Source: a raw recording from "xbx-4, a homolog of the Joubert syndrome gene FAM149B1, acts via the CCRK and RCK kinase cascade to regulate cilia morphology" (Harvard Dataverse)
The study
The authors study XBX-4, the C. elegans homolog of the Joubert syndrome protein FAM149B1, in sensory cilia. They film GFP-tagged XBX-4 in amphid, phasmid and AWA cilia of wild-type worms and of dyf-18 mutants (DYF-18 is the worm CCRK kinase).

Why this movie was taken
It is one of many recordings made for kymographs and particle velocity measurements. Recordings filed as not moving or discarded were deposited too, so particle movement should not be assumed. This one shows the tail of a live wild-type worm, imaged at the phasmid cilia. Grey is XBX-4::GFP, expressed from the xbx-4 promoter (promoter and tag order inferred from the file name); dendrites and tissue autofluorescence may also be visible. Single plane, one channel, 318 frames 0.301 s apart (0 to 95.3 s), 0.133 µm per pixel, 512 x 512 px. No stimulus is recorded; age, immobilisation and body orientation are unknown. Fixed contrast with gamma 0.5, so the brightest spots may clip; light smoothing, no bleach correction. The stack was probably motion-aligned before deposit: shifting black edges and whole-image jumps or rotations can be artefacts.

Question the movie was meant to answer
Does XBX-4::GFP move within wild-type phasmid cilia, and if so, in which direction and how fast?

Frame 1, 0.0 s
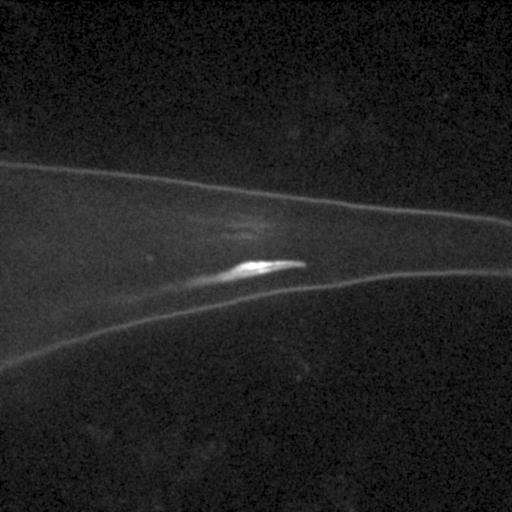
The phasmids are paired sensory organs in the worm's tail. On each side, PHA and PHB extend dendrites backward from the lumbar ganglion, each ending in a cilium that reaches the outside through a glial channel and senses chemicals. From work on other cargos, kinesin-II and OSM-3 carry IFT trains outward along the doublet-microtubule middle segment at about 0.75 µm/s, OSM-3 alone continues along the singlet distal segment at about 1.2 µm/s, and dynein returns them at 1.1–1.35 µm/s [PMC3112216]. The experiment asks whether XBX-4 travels with such trains, diffuses, or stays put; DYF-18/CCRK, mutated in the companion recordings, is a kinase of the pathway that regulates IFT and cilium length.

At the start, XBX-4::GFP is concentrated in one phasmid bundle pointing toward the tail tip. Two closely apposed strands, probably PHA and PHB, are brightest over about 4–5 µm, then continue as a thinner, dimmer stretch of similar length. Together these span about 9 µm, more than the roughly 7 µm reported for worm cilia [PMC9300729], so the bright part probably includes swollen dendritic endings as well as ciliary base and middle segment, with the distal segment beyond; no marker fixes those borders. Signal fades anteriorly into the dendrite, so some protein lies outside the cilium. Faint streaks alongside are probably the opposite phasmid, out of focus. The cuticle outline is probably autofluorescence. One frame shows enrichment, not transport.

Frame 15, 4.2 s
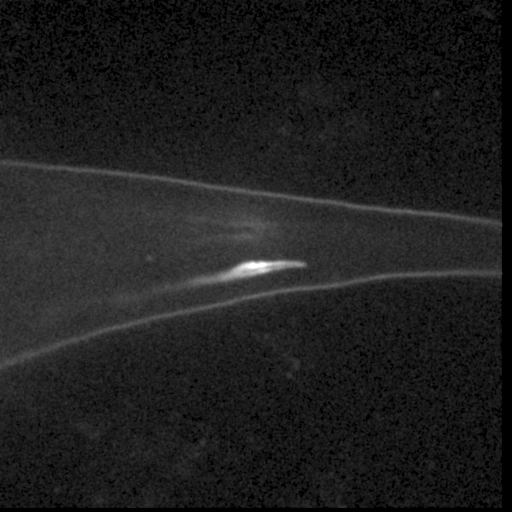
XBX-4::GFP keeps the same distribution in the phasmid cilia over these four seconds: the bright proximal part, the thinner distal stretch and the dim dendrite all hold their shape, and no discrete particle can be followed along them. At the IFT speeds known from other cargos, a train would cover roughly 3–5 µm in this time, a large part of a cilium. The stable profile could mean that most XBX-4 is anchored, but it fits equally well with diffusion or with balanced traffic in both directions, and saturation near the base could hide faint trains.

The worm itself slides slightly tailward, about 1.3 µm: specks outside the body shift with the image border, while the aligned cilia stay put. The opposite phasmid's streaks lengthen and soften, probably because a small roll or focus change alters which part lies in the plane; that is not evidence of XBX-4 transport.

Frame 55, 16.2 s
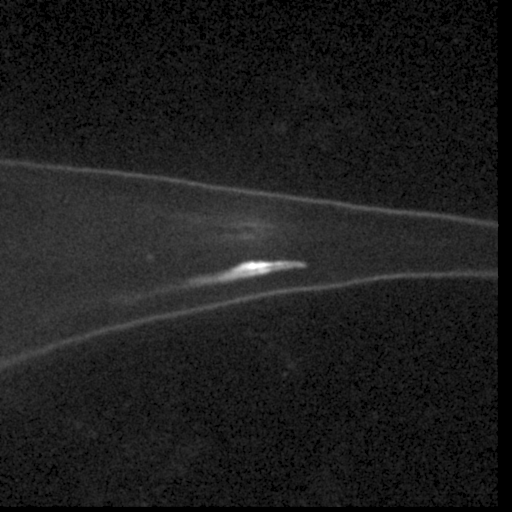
The phasmid cilia keep the same XBX-4 arrangement for another 12 seconds. XBX-4::GFP is still strongest in the proximal bundle, still thins into the distal stretch, and ends at the same tip position, with no sign of net build-up at the tip or drainage into the dendrite. Its brightness is less constant: after a slow fade, bundle, distal stretch and dendrite all brighten by about 10–20% within a second near 7 s, then fade again. A change that reaches the whole structure together, with no advancing front, is probably a small refocus rather than delivery of protein.

At speeds known for other IFT cargos, this is about long enough for a train to travel the whole cilium. No track can be followed even between successive frames, 0.3 s apart, so any traffic must be small beside the resident pool.

The opposite phasmid's streaks become shorter and fainter anteriorly, probably from continued slight roll or focus drift. The worm slides only about another 0.5 µm relative to the outside specks, more slowly than before, while a dim spot in the tail tissue stays in register with the cilia.

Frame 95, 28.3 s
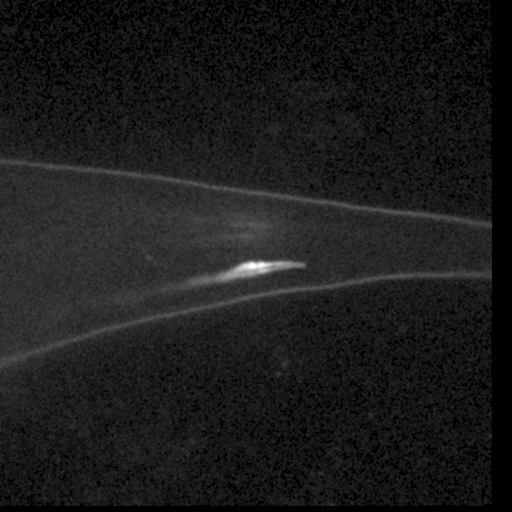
The phasmid cilia still hold XBX-4 in the same arrangement. Twelve more seconds of possible traffic leave XBX-4::GFP concentrated in the proximal bundle, thinner in the distal stretch and ending at the same tip, so the axoneme shows no visible lengthening or shortening and the tip gains no net cargo. Brightness fades, jumps back and fades again: near 20.5 s the bundle recovers by about a sixth within a second, and the dendrite brightens with it, which points to a small refocus rather than a pulse of cargo. Over the whole interval the proximal and distal signals still fall by roughly a tenth, and clipping near the base hides part of the loss. Focus and bleaching probably both contribute, since the tissue autofluorescence also falls steadily. Stable retention, or exchange in which entry and exit match, remains the likely explanation for the constant shape; a steady profile alone cannot separate the two, and no moving particle can be identified.

The dendrite's far anterior part becomes slightly less distinct, probably because it tilts out of the plane. The worm slides about another 0.8 µm tailward relative to the outside specks. One faint speck that appears briefly outside the cuticle is probably debris in the medium, not ciliary XBX-4.

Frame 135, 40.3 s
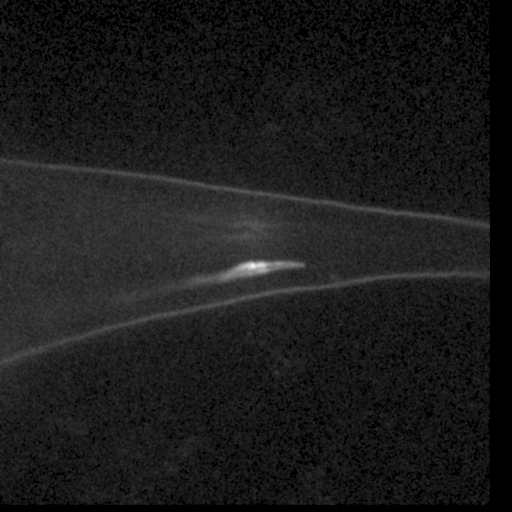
The phasmid cilia hold their XBX-4 in the same arrangement for another 12 seconds while the whole structure dims. XBX-4::GFP keeps its proximal maximum, its thinner distal stretch and its tip position, but proximal bundle, distal stretch and dendrite each lose about a quarter of their signal, most quickly around 31–32 s. Because all three fall together and neither tip nor dendrite gains signal, focus change with some bleaching is likelier than export; the tissue autofluorescence falls much less, only about 6%. The two strands also blur into one another. A resident or continuously exchanging pool still fits, and no particle can be followed even from frame to frame.

The tail has probably shifted slightly in depth: the opposite phasmid's streaks blur together, the dim spot in the anterior tail tissue fades almost to nothing, and a faint spot emerges beside the cuticle about 4 µm beyond the ciliary tip. Because that spot is separated from the cilium and never seen leaving it, it is probably autofluorescent material entering focus, not released XBX-4. The worm's tailward slide has slowed to about 0.3 µm over this interval.

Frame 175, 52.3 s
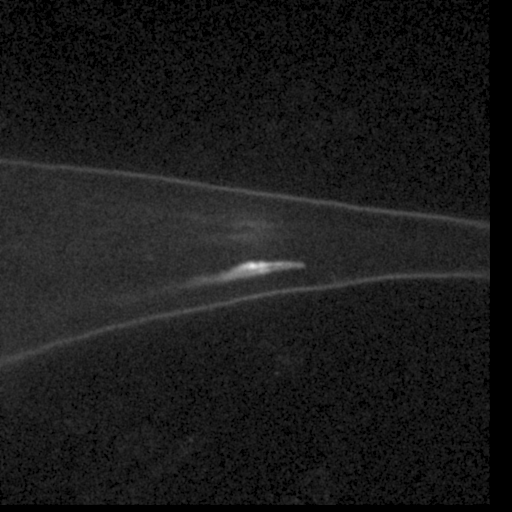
XBX-4 keeps the same distribution in the phasmid cilia over these 12 seconds. XBX-4::GFP still peaks in the proximal bundle, thins distally and ends at the same tip, with no particle that can be followed. Over nearly a minute, several times longer than an IFT train would need to travel a cilium this long, the tip has neither gained cargo nor retracted. That argues against large net transport, but not against balanced exchange or faint trains hidden by the resident pool.

The bundle goes on dimming, by about 15% up to 51 s, so that it holds only about half the signal it had at the start; the anterior dendrite fades further into the tissue background. In the last second of the interval the bundle begins to brighten again. With dendrite and distal stretch following much the same course, focus change with some bleaching explains this better than loss of XBX-4. The opposite phasmid's blurred streaks again separate slightly into two, which favours a small depth shift.

The worm has nearly stopped sliding: the specks outside it hold their position relative to the cilia, so residual body motion is now less likely to obscure ciliary traffic.

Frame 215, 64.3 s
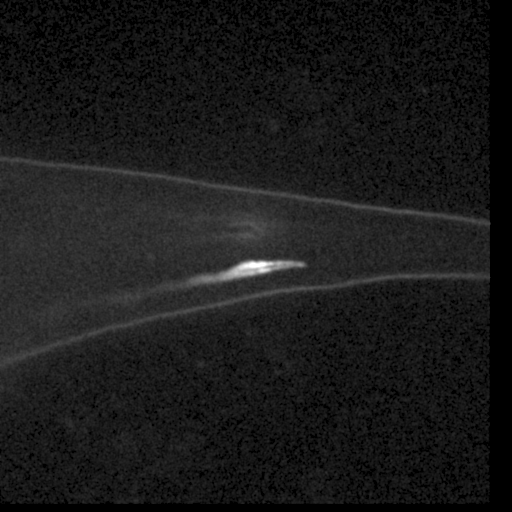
The phasmid cilia and their dendrites come back into focus abruptly, which explains this interval better than new XBX-4 delivery. XBX-4::GFP roughly doubles in the proximal bundle between about 53 and 55.4 s, with the steepest rise, around 54.5 s, taking only two or three frames. The two apposed strands separate by a thin dark gap and the dendrite becomes traceable much farther anteriorly. The gain appears in dendrite, bundle and distal stretch at the same moment rather than as an advancing front; a transported front would need several seconds just to travel the bundle. The opposite phasmid's haze also resolves into finer, hook-like streaks. A small depth or roll change would do all of this at once; a surge of dendritic transport would not sharpen both sides. Since bleached GFP would not return so quickly, most of the preceding dimming was probably focus as well.

The tissue autofluorescence does not rise with the cilia, as expected if diffuse background is less sensitive to focus. After the peak the bundle fades again, by about a tenth by 64 s.

The distal stretch still ends at nearly the same tip, without accumulation there. Even with the strands clearer, no particle can be followed, so anchoring and balanced exchange both remain possible.

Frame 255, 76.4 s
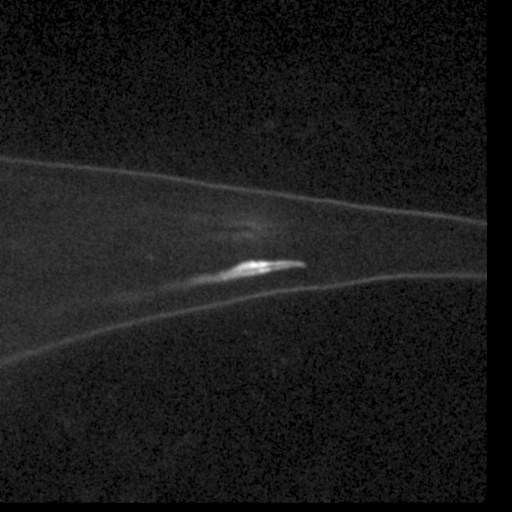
The phasmid cilia keep their XBX-4 in the same pattern for another 12 seconds, now with the two apposed strands well enough focused to stay distinct throughout. XBX-4::GFP remains brightest where the strands lie together, thins distally and ends at the same tip. The bright proximal segments keep their places instead of advancing or retreating along the strands, so much of this signal probably belongs to a slowly changing or continually replenished pool. No moving particle can be followed across it, even from frame to frame.

The proximal bundle loses a further fifth or so of its signal and the dendrite somewhat more, without a matching gain at the tip; bleaching and a small focus change are likelier than export. The opposite phasmid's hook also softens back into two faint streaks, favouring some depth change. A dim spot in the anterior tail tissue, probably the one lost around 40 s, is clearly visible again from about 72 s, supporting the view that it had left focus. The worm slides only about 0.4 µm tailward.

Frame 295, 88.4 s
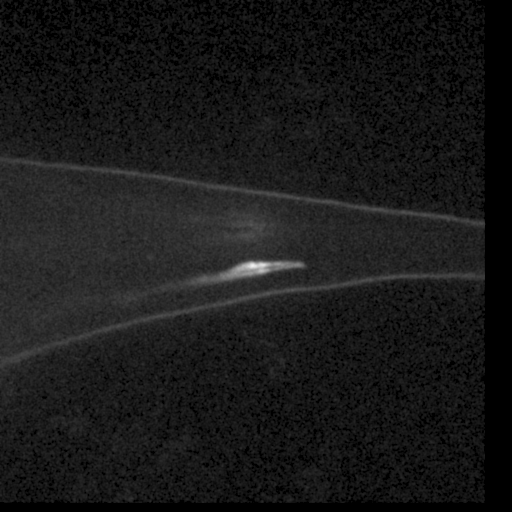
The phasmid cilia carry the same XBX-4 distribution through another 12 seconds. XBX-4::GFP stays highest where the two strands run together and extends through the distal stretch to the same tip. After almost 90 seconds, with neither tip build-up nor selective draining, any outward and return traffic must be nearly balanced or small beside the resident pool. A train at known IFT speeds would move only about 0.2–0.4 µm between successive frames, slow enough to leave a diagonal track, yet no reproducible track runs along either strand. Large, regular XBX-4 trains are therefore unlikely here; anchoring, diffusion and faint traffic would look alike.

The bundle dims by about another fifth, the strands are less sharply separated, and the opposite phasmid's two streaks merge into haze while the dim anterior tissue spot fades. That shared softening again favours a small depth change over XBX-4 leaving the cilia, though bleaching probably contributes. The worm slides only about 0.3 µm tailward, too little to alter this reading.

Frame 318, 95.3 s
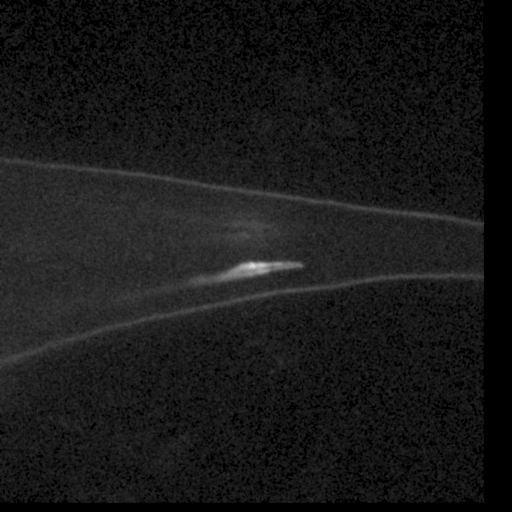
The phasmid cilia end the recording with the spatial distribution of XBX-4 essentially unchanged, though dimmer. XBX-4::GFP still peaks where the two strands lie together, thins distally and stops at nearly the same tip; the apparent tip shift of about 0.2 µm is within the frame-to-frame alignment jitter, so it is not evidence of shortening. Even at 0.3 s between frames, no particle can be followed.

The bundle loses about another tenth, bringing it to about half its brightness at 55 s. The strands blur together slightly and the anterior dendrite fades, while the opposite phasmid's haze separates again into two faint streaks. These opposite changes on the two sides favour a small roll or depth shift over XBX-4 redistribution, with bleaching probably adding to the dimming.

Across 95 s, the cilia show persistent XBX-4 enrichment without net build-up at the tip or selective loss from one region. Regular trains in both directions carrying 5% or more of the local signal would have left detectable tracks at full frame rate, and none appears. Whether the protein is anchored, diffusing or carried in fainter traffic remains unresolved here; photobleaching recovery would test exchange.

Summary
Paired PHA and PHB neurons send dendrites backward to sensory cilia in the tail. In work on other cargos, kinesin-II and OSM-3 carry IFT trains outward and dynein returns them [PMC3112216], supplying cilia that make no protein of their own.

Here XBX-4::GFP forms a graded pool: dim in the dendrite, strongest over about 4–5 µm where two strands, probably PHA and PHB, lie together, and thinner over a similar distal length (0 s). Because worm cilia are about 7 µm long [PMC9300729], the bright part probably includes dendritic endings. That pattern persists to 95.3 s. The tip stays within about 0.5 µm, with no visible growth, accumulation or selective emptying.

Brightness follows a sawtooth. Proximal signal falls by about half by 51 s, interrupted by quick partial recoveries near 7 and 20.5 s, then doubles between about 53 and 55.4 s. Dendrite, bundle and distal stretch brighten together, the strands separate and the opposite phasmid sharpens, so refocusing or roll probably explains these jumps. From 55 s the bundle halves again by 95.3 s; bleaching probably contributes, since tissue autofluorescence falls by about a third over the recording without recovering, but the strands blur too. The worm slides about 4 µm tailward overall, mostly early. The cilia therefore maintain a steady XBX-4 pattern; whether molecules are held or exchanged is unresolved.

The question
This movie does not show XBX-4 moving within wild-type phasmid cilia, and gives no direction or speed. Kymographs from all 318 frames, drawn along each strand and the dendrite, contain stationary bands and no reproducible diagonal track. A weak outward excess in the whole recording disappears when the abrupt refocus near 54 s is left out, and the few faint signals left are no stronger than those off the cilia. The result has a known reach: simulated trains at IFT-like speeds (0.5–1.4 µm/s), one about every 2.5 s in each direction, were nearly always detected in the strands at 5% of local signal, but often missed at 2%. Rare, irregular or fainter trains, diffusion and anchoring all remain possible, and the clipped brightest core could hide more. This is evidence against abundant, bright XBX-4 trains, not proof of immobility.

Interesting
1. XBX-4 is proximally enriched throughout. It may prefer the doublet-bearing middle segment, base or dendritic ending, but overlapping strands and greater thickness could also brighten this region. Confidence: high in the pattern, low in the cause. Test: co-image transition-zone and tubulin markers, normalising to a membrane or soluble fluorophore.

2. The tip never becomes a bright pool. XBX-4 may return efficiently or enter the distal segment sparingly, if it is transported at all. Confidence: moderate, because one plane could miss part of a tip. Test: photobleach the distal segment, and image XBX-4 in conditional dynein-2 mutants, looking for tip build-up.

3. XBX-4 extends into the dendrite, fading anteriorly over many micrometres. This could be a soluble reserve, vesicle-associated cargo or overexpression spill-over. Confidence: moderate that it is dendritic, low for its role. Test: tag endogenous XBX-4, compare with a dendritic marker, and bleach the cilium to see whether this pool refills it.

